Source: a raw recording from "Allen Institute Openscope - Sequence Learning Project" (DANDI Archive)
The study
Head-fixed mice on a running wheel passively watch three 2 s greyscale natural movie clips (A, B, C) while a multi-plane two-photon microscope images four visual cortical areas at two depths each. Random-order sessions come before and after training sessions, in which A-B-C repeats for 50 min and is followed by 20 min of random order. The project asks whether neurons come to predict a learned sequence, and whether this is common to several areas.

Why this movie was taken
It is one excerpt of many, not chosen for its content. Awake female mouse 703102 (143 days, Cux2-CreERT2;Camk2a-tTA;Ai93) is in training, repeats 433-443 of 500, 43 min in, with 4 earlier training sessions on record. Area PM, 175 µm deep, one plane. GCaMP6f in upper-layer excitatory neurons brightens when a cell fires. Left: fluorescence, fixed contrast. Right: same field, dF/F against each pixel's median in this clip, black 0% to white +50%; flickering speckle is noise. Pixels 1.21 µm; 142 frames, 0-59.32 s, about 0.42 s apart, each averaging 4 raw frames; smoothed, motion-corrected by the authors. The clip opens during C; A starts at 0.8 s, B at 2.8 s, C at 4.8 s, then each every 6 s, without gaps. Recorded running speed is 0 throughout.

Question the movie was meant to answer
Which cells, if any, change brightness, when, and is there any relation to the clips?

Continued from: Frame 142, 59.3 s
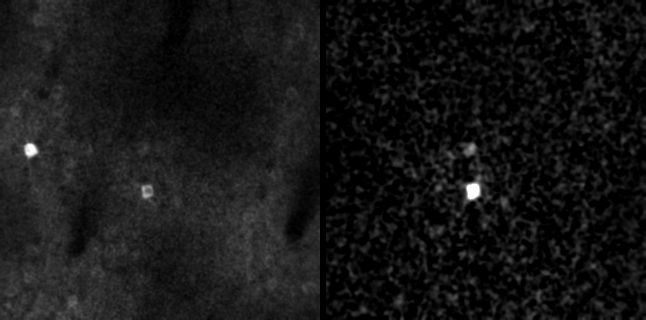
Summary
In this patch of area PM, upper-layer excitatory neurons fire sparsely, and a core of them does so on schedule. GCaMP6f reports recent bursts as somatic transients, most lasting under about a second, as calcium enters and is cleared; in this mouse line most isolated single spikes would go undetected at population scale (PMC8060029). As A-B-C repeats, small subsets take turns. Early in A, the cell near the persistently bright soma is strong in all ten presentations, and two others join each time with variable strength; the upper-edge A neuron is clear in only about half. A soma beside the ring cell rises modestly in mid-B every time. A lower-edge neuron is raised at all ten B-to-C changes (strongest from 22.7 s on) and in most early As. The central ring-shaped soma is raised in nearly every C, usually 0.3-0.7 s in, but nearly fails at 53.4 s. A late-C cell above the bright soma fires in about seven of ten cycles. Clip features reaching PM through visual cortex probably drive much of this. The faint field-wide glow that recurs with the clips, mainly early in B, also fills vessels, so it is probably stray monitor light, not firing.

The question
The movie answers which cells change and when, and the relation to the clips is clear: several cells keep their phase over about ten cycles far better than shuffled timing would. It does not say why. Rises just before a change (34.5, 46.7 s) could reflect current imagery or anticipation, and 0.42 s averaging blurs onsets. For the ring cell, a random-order session six days later in the same field helps: what appears to be the same cell again rises about half a second into C, in five of eight Cs, including all four after grey, and not in A, B or grey. That favours drive by C's imagery over a learned A-B-C order. The A cells gave no clear rise in three As there, but the image was dimmer and the sample small. None of this shows learning.

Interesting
1. The ring-shaped soma varies in strength while keeping its timing: near failure at 53.4 s, saturation at 59.3 s. In V1, responses to a repeated movie likewise come in precisely timed episodes whose gain changes across weeks (PMC8397750). With running absent, arousal, gaze, inhibition or adaptation could set the gain here. The variation is fairly certain, its cause unknown. In the random-order session it responded in all four Cs after grey but clearly in only one of four after another clip, so adaptation is a candidate. Relating amplitude to pupil size, eye position and preceding clip over all repeats would test this.

2. One upper-edge neuron fires around A-to-B in about seven of ten cycles, usually starting late in A (14.7, 20.6, 26.5, 38.7, 50.5, 56.4 s), but also late in C (12.2, 36.2 s) and late in B (34.5, 52.6 s). It may detect a feature shared by clip endings, or anticipate scene changes. Confidence is moderate. Random-order sessions and clips separated by grey screens would test it.

3. The persistently bright soma stays flat here, yet what appears to be the same cell brightens strongly for several seconds in the random-order session and briefly in a training session a week earlier. It is therefore an active neuron that was merely quiet in this minute; poor health is a weaker explanation. Its centre exceeds the fixed contrast, so whether its nucleus is filled cannot be judged. Why its resting signal is so high is unknown; post-hoc histology could show whether expression is unusual.

